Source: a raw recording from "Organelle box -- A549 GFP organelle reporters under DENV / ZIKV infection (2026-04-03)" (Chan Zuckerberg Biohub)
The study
Live A549 human lung adenocarcinoma cells, each well carrying one GFP-tagged organelle marker, were imaged in 3D every 6 h on a spinning-disk confocal in two uninfected wells, a Dengue-virus well and a Zika-virus well. With this marker there are 8 Dengue, 9 Zika and 18 uninfected fields; fields of one well may overlap and are not independent replicates.

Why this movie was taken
It is one field of the Dengue well (C1) in this collection, made to record organelle reporters with and without infection; it was not chosen for what it shows. Left: GFP-tagged LAMP1 (lysosome marker), maximum projection that may not span the whole cell depth, gamma 0.7, brightest parts can saturate. Right: label-free phase of the same field, one plane. Scale 0.352 µm per pixel. Only 4 frames, at 0, 6, 12 and 18 h after the first; filming began a few hours after virus was added, dose not given. No channel reports which cells are infected. Cells can move, divide or detach unseen between frames. Contrast is fixed; bleaching, drift and focus are uncorrected.

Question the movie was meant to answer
In a well given Dengue virus, do the distribution and brightness of LAMP1-GFP, and the shape and number of cells, change or stay the same over 18 h?

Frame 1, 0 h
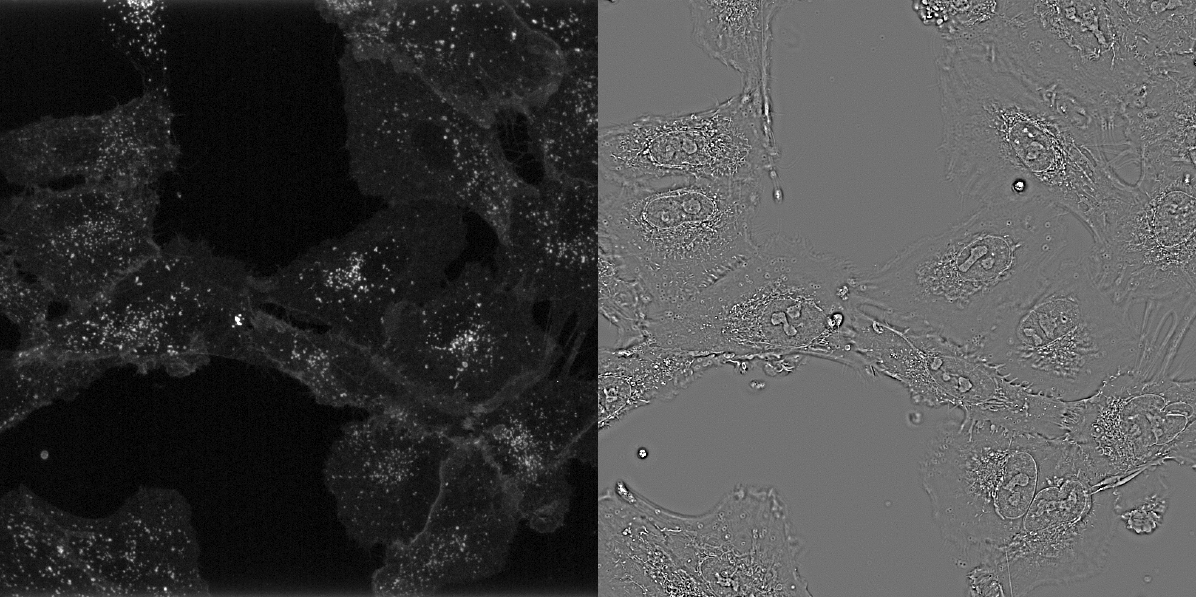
These A549 cells, an epithelial line from human lung adenocarcinoma, carry LAMP1-GFP, a heavily glycosylated protein of the late endosome and lysosome membrane. Lysosomes receive endocytic and autophagic cargo, digest it in an acidic lumen, and travel on microtubules: dynein draws them toward the nucleus, kinesins carry them outward. In other work, Dengue virus enters by endocytosis, fuses from acidified late endosomes (PMC2951369), replicates on ER membranes and alters autophagy, so lysosome position or abundance could shift as infection proceeds. The experiment asks whether this happens, and whether cells change shape or are lost.

At this point, a few hours after virus addition, the cells look mostly healthy: they are flat, spread and adherent, with intact nuclei, prominent nucleoli and granular cytoplasm, in a sheet broken by open gaps. Two shrivelled or granular bodies, one near the lower right and one at the top edge, are probably dead or dying cells already present. LAMP1 marks many separate puncta, some resolved as small rings, as expected for a membrane protein around a lumen. Two central cells gather them beside the nucleus, while most neighbours scatter them widely, so positioning already varies between cells. Faint LAMP1 at cell edges probably reflects protein passing through the plasma membrane. One cell cut by the top edge differs: its puncta are far brighter, yet its thin lamella carries almost no surface LAMP1. A saturated clump coincides with a refractile body, probably debris. Nothing here identifies infected cells; this is a starting state, not an uninfected baseline.

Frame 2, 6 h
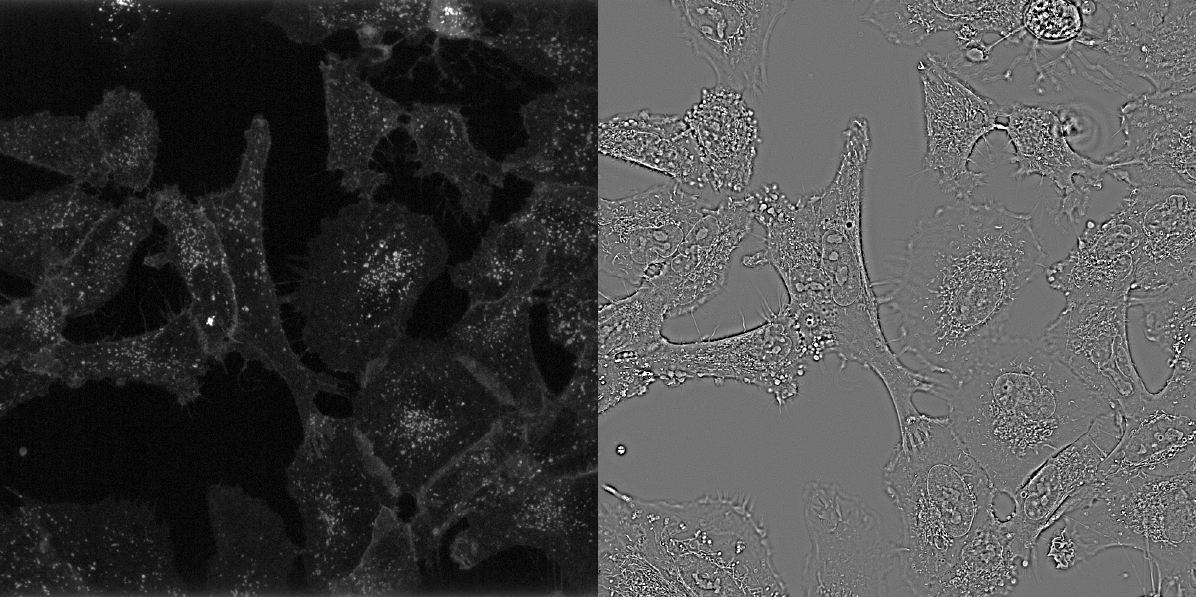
The A549 sheet has rearranged by migration, changes in cell shape and a rise in cell number: countable nuclei go from about 15-18 to about 25, while cells still cover about two thirds of the field, so each has less area. Division and immigration could both contribute. Two slender cells now lie beside the former gap, one extending a long process into it, while other cells have narrowed, leaving fine LAMP1-positive strands like the retraction fibres of withdrawing edges. Near the top, two smaller angular cells joined by a thin bridge stand where a broad cell had been; they could be daughters, but neighbours that pulled apart would look similar.

Lysosome positioning remains cell-specific: the two central cells, probably the same ones, keep juxtanuclear clusters, consistent with sustained dynein-biased transport, while most others keep dispersed puncta. Typical puncta are about a tenth dimmer, which bleaching or focus could explain; uninfected fields dim too.

One cell at the top edge is round, refractile and granular with concentrated LAMP1, tethered by branched retraction fibres. Rounding stacks lysosomes in the projection, so this need not mean more protein; mitosis or early death are both possible. Several cells have knobbly, bleb-like margins, suggesting stress, but such margins also occur in the uninfected wells, so they are not a sign of Dengue. The saturated clump now lies within a cell's outline, so it may be attached or internalised.

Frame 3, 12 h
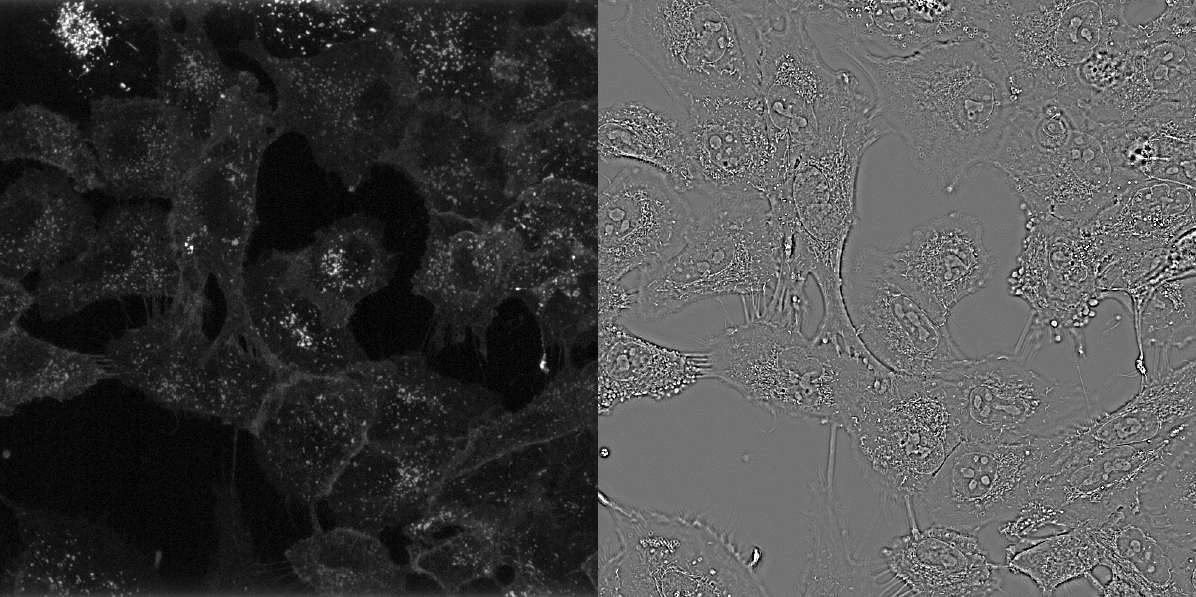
The cells have mainly respread: they now cover about three quarters of the field instead of two thirds, while countable nuclei change little, from about 25 to 27, so there is no detectable net loss. Where one broad central cell kept a juxtanuclear LAMP1 cluster, two smaller, touching cells now each hold a compact cluster beside the nucleus. They are probably its daughters, having inherited and re-gathered its lysosomes: their nuclei, roughly 190 and 240 µm², are each far smaller than its 370 µm², and their summed punctate LAMP1 is similar to what it held. Division was not seen, and neighbours could have moved in. The former second central cell can no longer be matched with confidence.

Cells have spread across much of the upper gap. The two angular cells appear to have flattened there, and the knobbly upper-left margin has smoothed, although a cell beside the lower gap stays knobbly. A cell farther right still has bleb-like bodies and trailing retraction strands, and a faint, rounded LAMP1 outline around its nuclear region suggests one cell lying over or inside another.

The round cell at the top is gone; within about 25 µm lies an unspread, granular body with hazy LAMP1, possibly its corpse, though the cell may instead have respread. A very LAMP1-bright, flat cell has moved in at the upper left, probably the one cut by the top edge since 0 h. Its lamella carries much less surface LAMP1 than its neighbours', so abundant lysosomes or autofluorescent contents fit better than generally high reporter expression. Most other cells keep dim, scattered puncta, with no field-wide redistribution attributable to Dengue.

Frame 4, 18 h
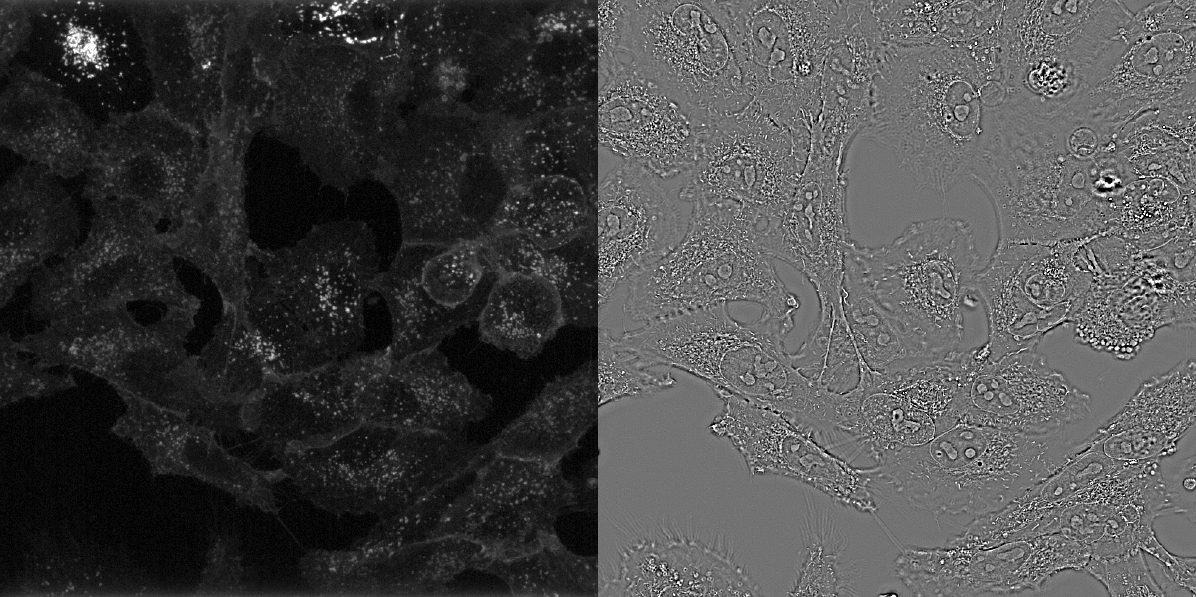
The cells keep remodelling the sheet without detectable net loss, with about 28 countable nuclei and unchanged coverage. The upper of the two probable daughters has spread into the central gap, and its lysosomes have loosened modestly from a compact cluster into a broader band beside the nucleus. Flattening could spread them this way without any loss of dynein-driven transport. Its partner, now overlapped by that cell and by the slender cells, keeps a tight cluster, so positioning diverges even between these neighbours. Along the lower gap, a spindle-shaped cell has pulled partly away, with fine LAMP1-positive strands between it and its neighbours.

On the right, the bleb-bearing region now contains sharp rounded outlines rimmed by LAMP1. The smallest, about 20 µm across, encloses its own lysosomes and a nucleus with intact envelope and nucleoli, which argues against mitosis; a second, flattened nucleus lies against it. One cell inside another or stacked over it would both look like this. A larger outline, about 29 µm across, belongs to a thick, granular cell with a knobbly border, where rounding steepens the membrane and strengthens its rim in projection; stress or mitotic rounding remain possible there.

The LAMP1-bright upper-left cell stays flat and bright, with its lamella still nearly free of surface LAMP1, suggesting a persistent cell-specific trait. The granular body near the top has persisted without respreading, which favours a dead cell. Most cells still show scattered puncta, so this field shows local variation but no uniform lysosomal response or widespread death attributable to Dengue; attribution needs an infection marker.

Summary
LAMP1-GFP marks late endosomes and lysosomes, whose positions reflect the balance between dynein-driven inward and kinesin-driven outward transport, and also cell shape. At 0 h, most of these A549 cells scatter lysosomes through a flat cytoplasm, while two central cells gather them beside the nucleus, and one cell at the top edge has very bright lysosomes but almost no surface LAMP1. By 6 h, more cells share the same covered area; many have narrowed, leaving LAMP1-positive retraction strands, several have knobbly margins, and one is round and refractile. By 12 h, cells have respread. Two small touching cells, probably daughters of one broad central cell, hold compact lysosome clusters; the LAMP1-bright cell has moved further into view; and an unspread granular body, probably a dead cell, lies near where the round cell had been. By 18 h, the upper probable daughter has spread and its cluster has broadened, while its partner stays compact. LAMP1-rimmed round outlines, faint at 12 h, are sharp among the cells on the right. Overall, the sheet kept migrating and remodelling, probably with some proliferation, while lysosome positioning varied from cell to cell.

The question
The movie answers this partly. Lysosome distribution changes locally, but all four frames show mostly scattered puncta with a few juxtanuclear clusters, and no field-wide shift. Typical puncta dim by about 16% over 18 h; in three uninfected fields they dim by 16-26%, so the dimming needs no Dengue explanation and bleaching or focus could cause it. The very bright cell was probably bright from the start, and similar cells occur in an uninfected field. Countable nuclei rise from about 15-18 to about 28, mostly by 6 h, and coverage goes from about 66% to 77% of the field, through division, immigration or both, so hidden losses remain possible. Three uninfected fields also gained coverage, by 10 to 33 percentage points, and show knobbly margins and rounded or granular bodies too. Nothing here can be assigned to Dengue: there is no infection marker, and these few fields come from single wells.

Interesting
1. The probable daughters at 12 h both have clustered lysosomes, then diverge by 18 h. Positioning may be inherited and then reset by spreading. Confidence is moderate for division, since each nucleus is far smaller than that of the broad cell before them, and low for inheritance. Imaging every few minutes with a nuclear label, and measuring clustering against cell area, would test this.

2. The smallest LAMP1-rimmed outline at 18 h encloses an intact nucleus and its own lysosomes, with a flattened second nucleus beside it. This resembles entosis, in which the outer cell's nucleus becomes crescent-shaped (PMC10907354), but stacked cells are as likely. Confidence is low. Full z-stacks with a membrane dye would show enclosure, and ROCK inhibition should reduce entosis.

3. One cell holds very bright lysosomes but almost no surface LAMP1 in all four frames, unlike its neighbours. It may retain more LAMP1 in lysosomes, or contain autofluorescent material with little reporter. I am confident of the difference, not of its cause. Imaging a second colour channel for autofluorescence, and staining surface and total LAMP1 together with Dengue NS3, would separate these.

